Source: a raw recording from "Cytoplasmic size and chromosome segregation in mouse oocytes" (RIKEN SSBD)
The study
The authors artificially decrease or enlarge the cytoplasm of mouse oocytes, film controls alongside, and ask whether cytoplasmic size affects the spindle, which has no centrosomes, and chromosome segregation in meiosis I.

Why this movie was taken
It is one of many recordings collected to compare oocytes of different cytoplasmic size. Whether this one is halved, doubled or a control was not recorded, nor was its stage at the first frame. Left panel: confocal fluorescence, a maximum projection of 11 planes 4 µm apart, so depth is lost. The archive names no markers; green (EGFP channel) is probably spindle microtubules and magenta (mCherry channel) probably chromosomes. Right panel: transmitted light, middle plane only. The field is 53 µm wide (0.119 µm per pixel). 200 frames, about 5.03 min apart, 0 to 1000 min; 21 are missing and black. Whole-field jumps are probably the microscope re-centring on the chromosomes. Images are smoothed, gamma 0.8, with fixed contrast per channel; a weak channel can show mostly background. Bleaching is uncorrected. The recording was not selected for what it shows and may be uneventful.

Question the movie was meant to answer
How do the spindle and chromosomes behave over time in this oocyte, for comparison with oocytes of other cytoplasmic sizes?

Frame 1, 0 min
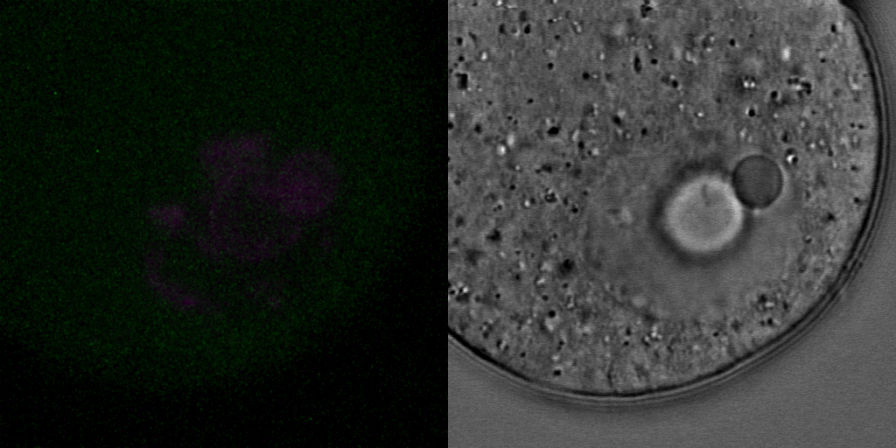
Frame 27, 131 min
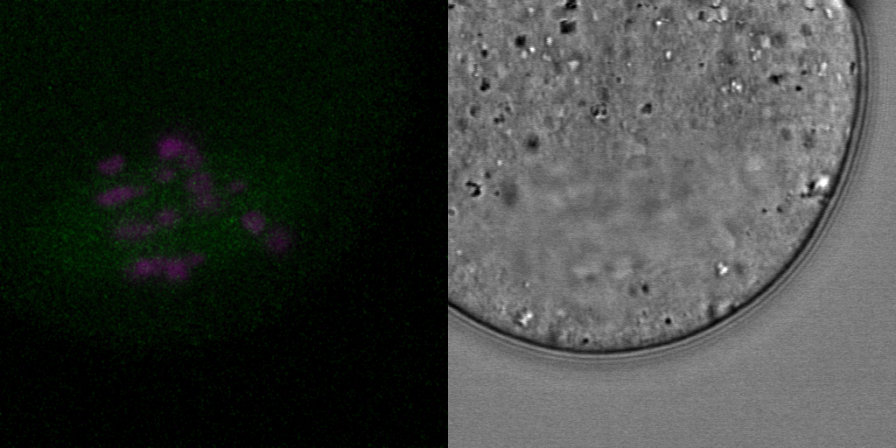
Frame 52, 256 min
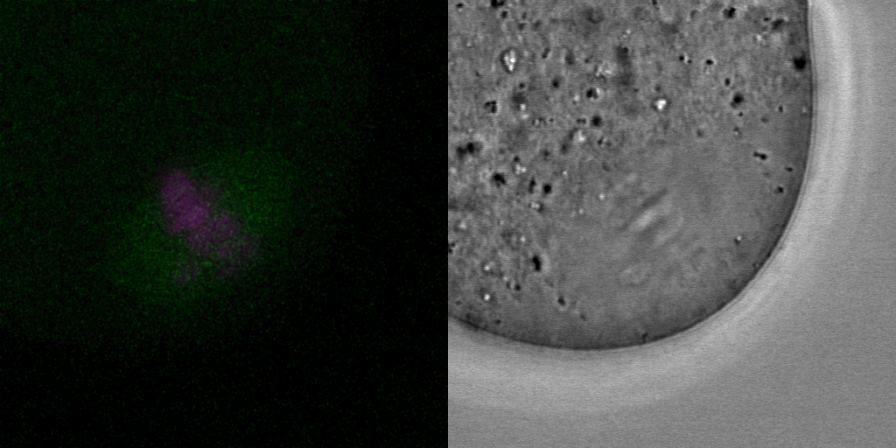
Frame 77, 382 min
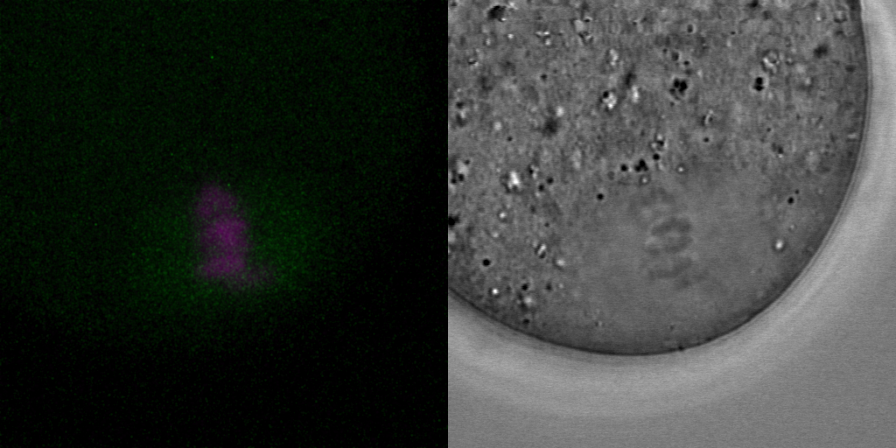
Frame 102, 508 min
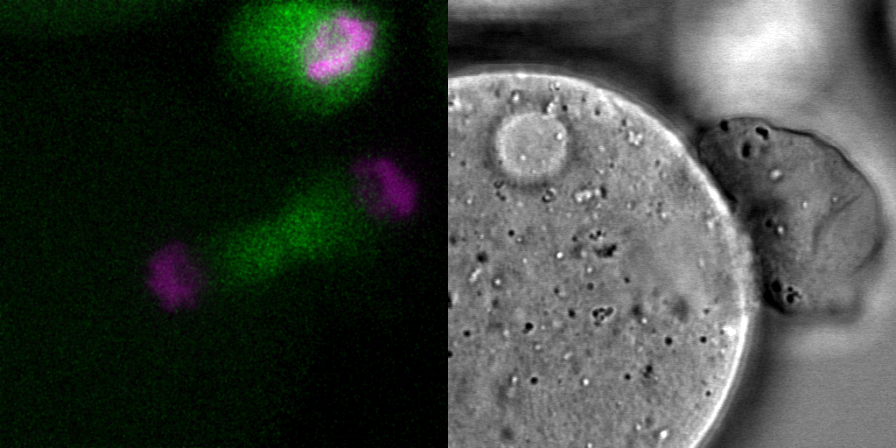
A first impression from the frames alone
Cortical curvature suggests that the tracked oocyte is small, possibly of the halved class. Seen: the sharp membrane arc fits a radius of about 28-32 µm by eye in several frames, or a profile about 57-64 µm across. Established: an intact mouse oocyte is usually near 75-80 µm across, and halving its volume would give roughly 60-63 µm. Inference: the size class, which the notes called unknowable, may be recoverable. An off-equator section would underestimate size, but a sharp edge and similar curvature across re-centrings make a very shallow section less likely.

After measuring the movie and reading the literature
This egg cell is small, possibly deliberately halved
Measured from its visible edge, the filmed mouse egg is about 60-64 µm across, smaller than the published 70-80 µm; it could be one whose cytoplasm was halved on purpose, but without a labelled control it could also be a small ordinary egg.

The question is whether this oocyte is small, and whether that places it in the halved class. The second part cannot be settled: none of the four movies is labelled, and the record does not give the class.

The small size is real for this one cell. The most reliable stretch is frames 1-25, before the spindle deforms the cell: median radius 30.6 µm on an arc of about 157° in 23 frames, so the cell is about 60-64 µm across. In 87 of 87 accepted frames a 31.5 µm circle fits better than a 35 or 37.5 µm one. One part of the first reader's argument fails: around metaphase the cortex is tightly curved at one place (25 µm) and flatter on its flanks (37-44 µm). The large two-nucleus cell shows why this matters, as its later local radius falls below 33 µm in 24 of 53 frames. Only the early, long arcs are used.

Could the processing have produced this? Transmitted light shows a single plane, so an off-equator cut would make the cell look small. The fluorescence projection, which spans about 40 µm of depth, tests that. Its outline passes the transmitted-light edge by more than 1 µm in 0 of 87 frames, while a 75 µm sphere would overhang by 3.8-6.9 µm; the same measure finds an overhang in 41 of 54 late frames of 4_2_L18. It assumes the plane lies mid-stack, and it does not measure the cell's height. The cropped field is the other risk, since only part of the outline is visible.

Comparison is divided. 4_2_L18 has the same radius, 31.4 µm, and two movies from another day start at 75 µm or more if round. Halving a 75-80 µm oocyte predicts 60-64 µm, and the nearest paper opened gives 70-80 µm for mouse oocytes (PMC4728387). Against this, half the two-nucleus cell would have a radius of 30-37 µm, a range that includes this cell as a control, and neighbours in both small-cell movies look as small (27-33 µm, short arcs). I put halved at 55-60% and a small control at 35-40%. The cause is untested, since no manipulation is seen.

Making small oocytes is the source study's own manipulation, stated in its abstract; the paper itself could not be read. What remains is an annotation of one archive file, not new biology.

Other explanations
1. Ordinary or small control oocyte of about 63 µm (about 35-40%). For: neighbours of similar radius; half of the two-nucleus cell may be this large. Against: published 70-80 µm; L19, with one nucleus, has a section of at least 75 µm if round, though L19 may be a doubled cell.
2. Off-equator section of a full-sized oocyte (below 5%). Against: overhang above 1 µm in 0 of 87 frames, where a 75 µm sphere would give 3.8-6.9 µm. Assumes the transmitted-light plane is mid-stack.
3. Local curvature of a larger non-spherical cell (below 5% for frames 1-25). Real elsewhere: thirds differ at metaphase, and the large L30 cell gives R below 33 µm in 24 of 53 frames of 24-79, so short-arc radii after spindle formation underestimate size. Unlikely early: arc of about 157° on one circle. A cell taller or flatter in depth than in plane is not tested.
4. Doubled oocyte: below 2%.

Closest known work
Nearest opened paper: PMC4728387 (passages read). It states mouse oocytes are 70-80 µm and is the size reference here; it transfers germinal vesicles and does not halve oocytes. What is left as new: only the size of this unlabelled archive cell.
- Kyogoku & Kitajima 2017 (no PMC id found; abstract only): the same experiment.
- PMC12800424 (passages read): half- and double-sized mouse embryos; cites work on oocytes with reduced volume. Embryos, not meiosis I.
- PMC4757572 (passages read): cell volume and spindle length in 2-cell blastomeres.
- PMC7253481 (passages read): same laboratory; electrofusion of zona-free oocytes.
- PMC12457643 (passages read): same laboratory's EGFP-Map4 and H2B-mCherry imaging; cites the source.
- PMC8977058 (passages read) and PMC4140848 (passages read): no cell size that bears on this.

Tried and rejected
Texture segmentation gave R about 36 µm by following the halo (rejected on overlays). Metaphase arcs were rejected as a size measure. L30 and L19 radii vary with frame and arc (about 31-47 µm), and some traces left the membrane, so only the field-filling bound is relied on. Some seeded traces of the main cell also failed (frames 1 and 9). Neighbour arcs are short, at unknown depth, and some traces failed. Raw z-stack sphere fit: not possible. Ten literature searches did not find the source paper.

